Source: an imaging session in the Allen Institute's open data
# Seven pictures hold VIP cells down, and the eighth lets them rise

For most of an hour, the 27 VIP interneurons in this patch of a mouse's primary visual cortex were nearly quiet. That is odd, because these cells are known to fire during running, and this mouse ran for 78% of the time. Then, every few minutes, most of them would rise together and stay up for many seconds. The episodes look like changes of mood or attention, but they mostly followed the screen. Of eight well-known photographs flashed at the mouse, seven kept the cells down, and one left them nearly as active as if the screen were blank.

Much of the session fits a simple account. Running pushes these cells up, each flash of a familiar picture pushes them down, and the strength of the downward push depends on the picture. A few cells break the rule and are excited by the flashes instead.

## The circuit and the experiment

VIP cells, named for the vasoactive intestinal peptide they make, are inhibitory neurons that mainly inhibit other inhibitory neurons. Their chief targets are somatostatin cells, which inhibit the dendrites of excitatory pyramidal cells and also inhibit VIP cells in return. When VIP cells gain the upper hand, pyramidal cells are released. Other work shows that running recruits VIP cells and that large, high-contrast patterns recruit their somatostatin rivals (Dipoppa and colleagues, 2018; Millman and colleagues, 2020). Familiar pictures suppress VIP cells, whereas new ones excite them (Garrett and colleagues, 2020).

The cells here lay 175 µm deep, in upper layer 2/3, within a field of about 350 by 400 µm. They carried the calcium indicator GCaMP6f and were imaged 31 times a second. Activity below means the percentage by which fluorescence exceeded a cell's resting level, averaged over cells unless stated otherwise. Changes in it are given in percentage points. The resting level includes a large instrument background, so the percentages understate the true changes, especially in dim cells. Noise alone would give a silent cell nearly 2%.

The mouse, a five-month-old female, saw a picture for a quarter of a second every 0.75 s, with grey in between. One picture repeated for a block lasting typically 15 s, and she earned water by licking when it changed. About 3% of flashes were left out. Five minutes of blank grey screen came before and after the task, and ten showings of a 30-second film ended the session. She knew the pictures from 19 earlier sessions but performed impulsively. She caught 62 of 164 changes, licked on 4 of 24 trials without a change, and cut short 749 of 937 trials by licking early.

## The picture sets the level

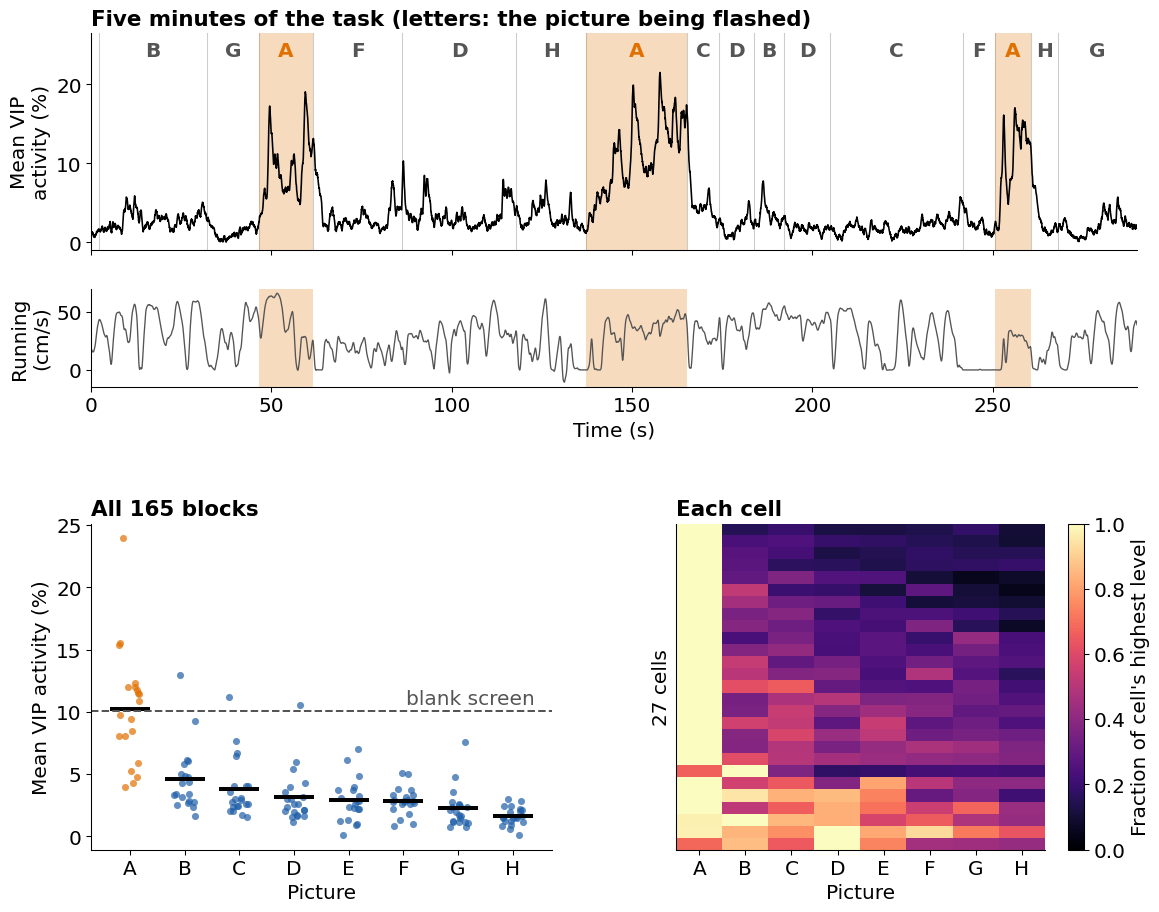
**One picture left the population three times as active as the rest.** The pictures are lettered here from A to H, in order of the activity that went with them. During blocks of A, activity averaged 10.2%. Under the other seven it ranged from 4.6% down to 1.6%, with a mean of 3.0%. Picture A gave the highest level in 23 of the 27 cells, and in 22 and 21 cells in the two halves of the session taken separately. The median cell was 2.7 times as active under A as under the others.

These values come from the grey gaps between flashes, when the screen was the same whichever picture was in play. The level built over four to eight flashes after A arrived. It fell on all 20 occasions when A was replaced, getting halfway down in 1.1 s. Slow calcium clearance contributes to this smoothness, so firing may switch faster. The hold of the other pictures was not absolute: the three largest bursts of the task, briefly reaching 40% to 50%, all began under them.

The mouse's state does not explain the difference between pictures. Her pupil and licking were no different under A. She ran somewhat faster, 30 against 24 cm/s, but ran almost as fast under B and C with less than half the activity. In held-out blocks, picture identity predicted 26% of the flash-to-flash variance of the population. Running, pupil, licking and reward together predicted no more than 3%, and gaze, brain movement and elapsed time added nothing. With all the surrounding tissue's glow subtracted, 22 cells still favoured A.

The cells also distinguished the pictures that held them down. With A set aside, their pattern identified which of the other seven was playing in 54% of held-out blocks, against 14% by chance.

The likeliest explanation is that A suppresses least. Its flashes still pushed many cells down for a moment, but the level between them matched the 10.1% seen on the blank screen after the task. Cells that were active on that blank were also the ones active under A (rank correlation 0.84, against 0.63 for the other seven), although A matched the blank before the task no better than they did. My guess is that A has little contrast in the part of the scene this patch of cortex sees, and so recruits few somatostatin cells. Weak contrast can also excite VIP cells directly (Millman and colleagues, 2020), which would look similar. The photographs were not available to check either idea. Nothing suggests that A meant something special to the mouse, who caught 6 of 20 changes to it, close to her usual rate.

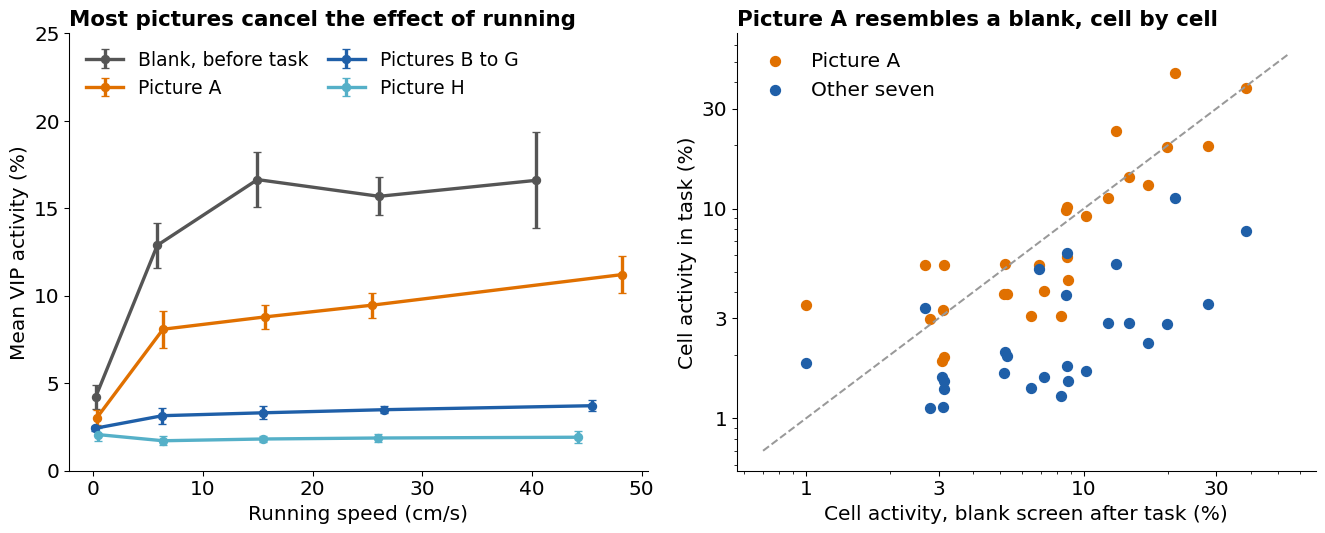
**The other pictures nearly cancelled the effect of running.** On the blank screen before the task, the cells behaved as expected. Activity rose from 4.2% when the mouse stood still to 16.2% when she ran, and 26 of 27 cells took part. Most of the rise was complete by 15 cm/s. Under picture A, running still worked, lifting activity from 3.0% to 9.5%. Under the other seven it gave only a small rise, from 2.3% to 3.2%. Under H it gave none, even at more than 40 cm/s.

Put the other way round, the pictures barely differed when the mouse was still, with all eight between 2.1% and 3.0%. Sustained activity needed both a moving animal and a permissive scene. This is what one would expect if running supplies excitation, perhaps through acetylcholine, while picture-driven inhibition keeps the cells below firing threshold. A cell that is already silent cannot show further suppression in its calcium signal.

There are two cautions. The mouse stood still for only 38 flashes of A, in six blocks. Also, a blank screen has no single level. Activity was higher before the task than after it, partly because most cells dimmed over the hour, and it slid from 15% to 7% over the final five blank minutes. For a running mouse, picture A falls toward the low end of the blank-screen range, and the exact match is partly luck.

## Gaps, flashes and rewards

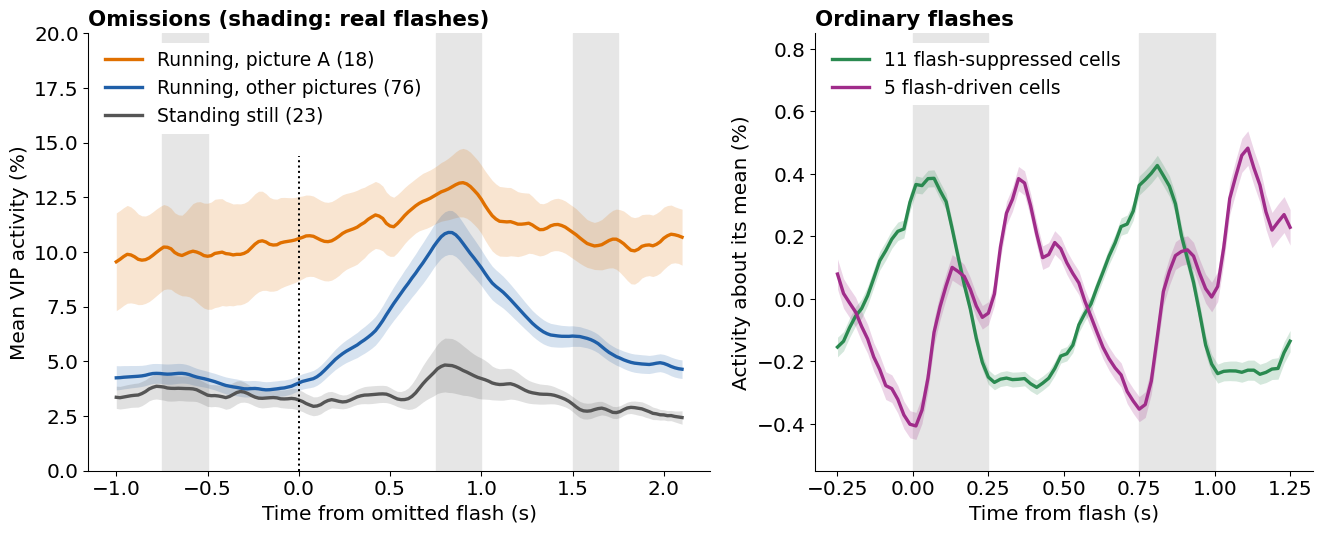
**A missing flash let the cells climb, provided the mouse was running.** VIP cells are known to ramp up when a familiar picture is omitted, and 25 of these 27 did so across 137 omissions. They reached half their peak at a median of 0.53 s after the flash was due, with a range of 0.39 to 0.65 s. The population peaked at 0.84 s, about 90 ms after the next picture appeared, and then fell at once.

The average hides a very uneven response. Only 40% of omissions produced a rise clearly beyond ordinary fluctuation, and the largest tenth supplied half of the total. The rise averaged 5.1 points during running and 0.7 points at rest, where the typical omission produced nothing. The preceding picture may matter too. During running, omissions raised activity by 5.9 points among the suppressing pictures and by 2.5 points among flashes of A, or 3.6 without one extreme case. With only 18 such omissions under A, the difference was clear only after allowance for speed and time in the session (p = 0.01).

A smaller rise after A would suit recovery from inhibition better than a pure signal of surprise, because after A there is less to recover from. After the other pictures, the ramp in the running mouse peaked at 10.8%, about the level that A and the later blank screen sustained. Electrical recordings in this task have likewise been read as an after-effect of the last picture (Nitzan and Buzsáki, 2025).

Some results sit less well with that reading. The ramp was still rising when the next flash cut it off, so it might have overshot the blank level. It also grew during the session. At matched speeds of about 18 cm/s, it averaged 1.4 points in the first 20 minutes and 4.5 points afterwards. This was only the mouse's second session with omissions, so the growth could reflect learning. A slow change of state would serve as well, since her pupil widened and her running quickened through the hour.

**Five cells kept the opposite rhythm to their neighbours.** Ordinary flashes left an average ripple of less than one point, visible over thousands of repeats. Eleven cells climbed through the grey gap, peaked 60 ms after the picture appeared, and dropped while it was on. In the running mouse their drop was largest under A, about 1.4 points against 0.4, presumably because they had more activity to lose. Five others were lowest at picture onset. As a group they rose twice, peaking about 0.13 s after the picture came on and again about 0.11 s after it went off. The remaining eleven had no clear sign. Each cell's tendency was stable across separate sets of blocks (rank correlation 0.86).

This small difference carried over to other conditions. The five flash-driven cells included the only two with no omission ramp, and among the rest, the more flash-driven cells tended to ramp later. Flash-driven cells also favoured the film over the blank screen, by a median factor of 3.3, against 1.0 for suppressed cells. A change of picture did not separate the groups, adding up to about one point to the usual rhythm of each. The cells probably differ in how much visual excitation they receive relative to visual inhibition. They could be distinct molecular subtypes, but the measurements fit a continuum equally well.

**Reward was followed by quiet.** During early learning of a sound task, reward excites most VIP cells across the cortex (Szadai and colleagues, 2022). In this long-trained mouse, no cell rose significantly in the second after water arrived. Activity fell from 5.7% before a detected change to 2.6% two to six seconds later, with 26 of 27 cells declining. After missed changes it hardly moved, from 4.3% to 4.1%.

Stopping to drink accounts for part of this. Yet even when the mouse was running again, within eight seconds of the change and with A excluded, activity was 1.9% after a reward and 3.2% after a miss. The gap survived allowance for picture, speed and time in the session (p = 0.001). Drinking may briefly lower the arousal-related drive to these cells in a way that wheel speed does not capture.

The cells were also a little more active before detected changes than before missed ones, even with A excluded. That difference was only marginal once picture, speed and time in the session were all taken into account (p = 0.07). This session therefore gives no firm evidence that VIP activity helped the mouse see the change.

## Neighbours and outliers

**The cells fluctuated together, and near neighbours more so.** With each picture's average effect removed, 99% of cell pairs were still positively correlated. The mean correlation was 0.34 for cells within 100 µm of each other and 0.24 for cells more than 300 µm apart (p < 0.001 against shuffled positions). The slope remained after stricter removal of background glow, and it appeared on the blank screen too. During the film, correlations were higher overall and the slope was not reliable. A broad common input with a weaker local one on top would produce this pattern.

The four cells that did not favour picture A were the four nearest one edge of the field. Chance would place them so about once in 700 tries, although the pattern was noticed after the fact. They may look at a slightly different part of the scene, which would suit a local-contrast explanation. The boundary is surprisingly sharp for that, since strongly A-favouring cells lay just beside them.

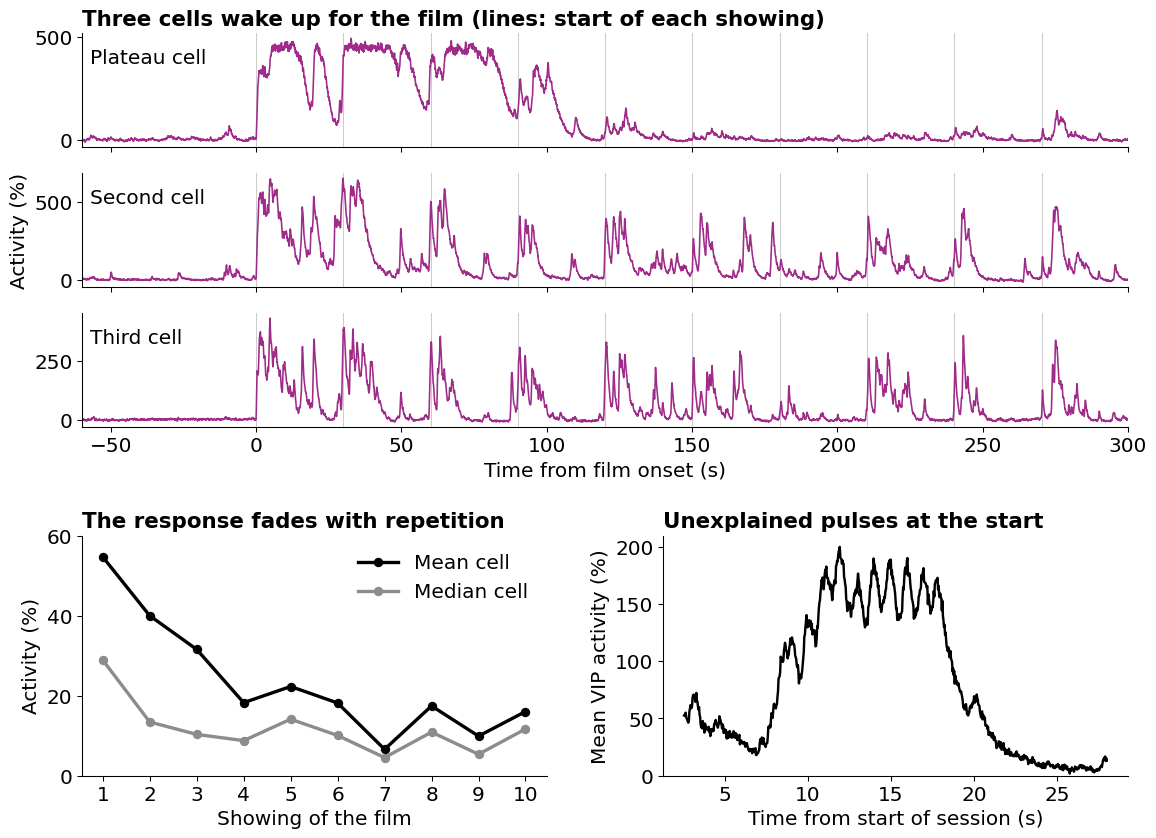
**Three cells were driven hard by the film.** They had averaged an unremarkable 4% to 8% through the task. During the film they averaged 68%, 127% and 131%, which is 10 to 25 times their levels on the preceding blank screen. They were the brightest cells in the field, which flatters their percentages, but no other cell much more than tripled its blank level. Two of them belonged to the flash-driven group. The film shaped the other cells too: all 27 followed its time course more closely than chance, with a median correlation of 0.39 between showings.

The response wore off quickly. Population activity was 55% on the first showing and averaged 14% over the last five, and every cell declined. Running speed and pupil size were much the same on early and late showings. One cell was extreme. It jumped to a plateau near 450%, perhaps saturating the indicator, and averaged 330% to 390% over each of the first three showings. During the fourth it collapsed, and it averaged only 3% to 32% on each of the last six. The other two cells faded to between a quarter and a third of their first response but kept firing in large bursts, so the near-complete shutdown probably belonged to that cell or its particular inputs.

This fading resembles the known preference of VIP cells for new images, compressed into two minutes. Ordinary adaptation to a moving scene could also produce it, and there was no second film to tell the two apart.

**The strongest activity of the session came before the task began.** From about 8 to 18 s into the recording, when the screen is listed as blank, population activity averaged 148%, about 35 times its task mean, and the median cell averaged 78%. Twenty-one cells reached their highest level of the session in this episode, and 26 pulsed at almost exactly one beat per second. The brain was steady and the mouse did not lick. When the pulses ended, background light in the microscope dropped for two seconds and the pupil widened by nearly half, as if the screen had gone dark.

So regular a beat suggests an unlisted display, perhaps a ten-second countdown, although that is a guess. The episode is left out of the blank-screen values above. Whatever caused it, it shows that the cells were capable of large responses, and that the task mostly used only a sliver of their range.

## What the session suggests

These observations come from one field in one mouse. Somatostatin and pyramidal cells were not recorded, so the inhibition invoked here is inferred from other work.

Within those limits, VIP activity in this patch was, during the task, a poor gauge of running or arousal taken alone. It was high when the mouse moved and the scene allowed it: on a blank screen, late in an unusually long gap, or under one particular photograph. The first showings of a film drove it higher still, so vision can excite these cells as well as restrain them. If they release pyramidal cells as they do elsewhere, then running would boost this piece of cortex by that route under some pictures and hardly at all under others. If local contrast is the cause, a patch looking at another part of the scene should be released by a different picture, a prediction that a second imaging field could test.

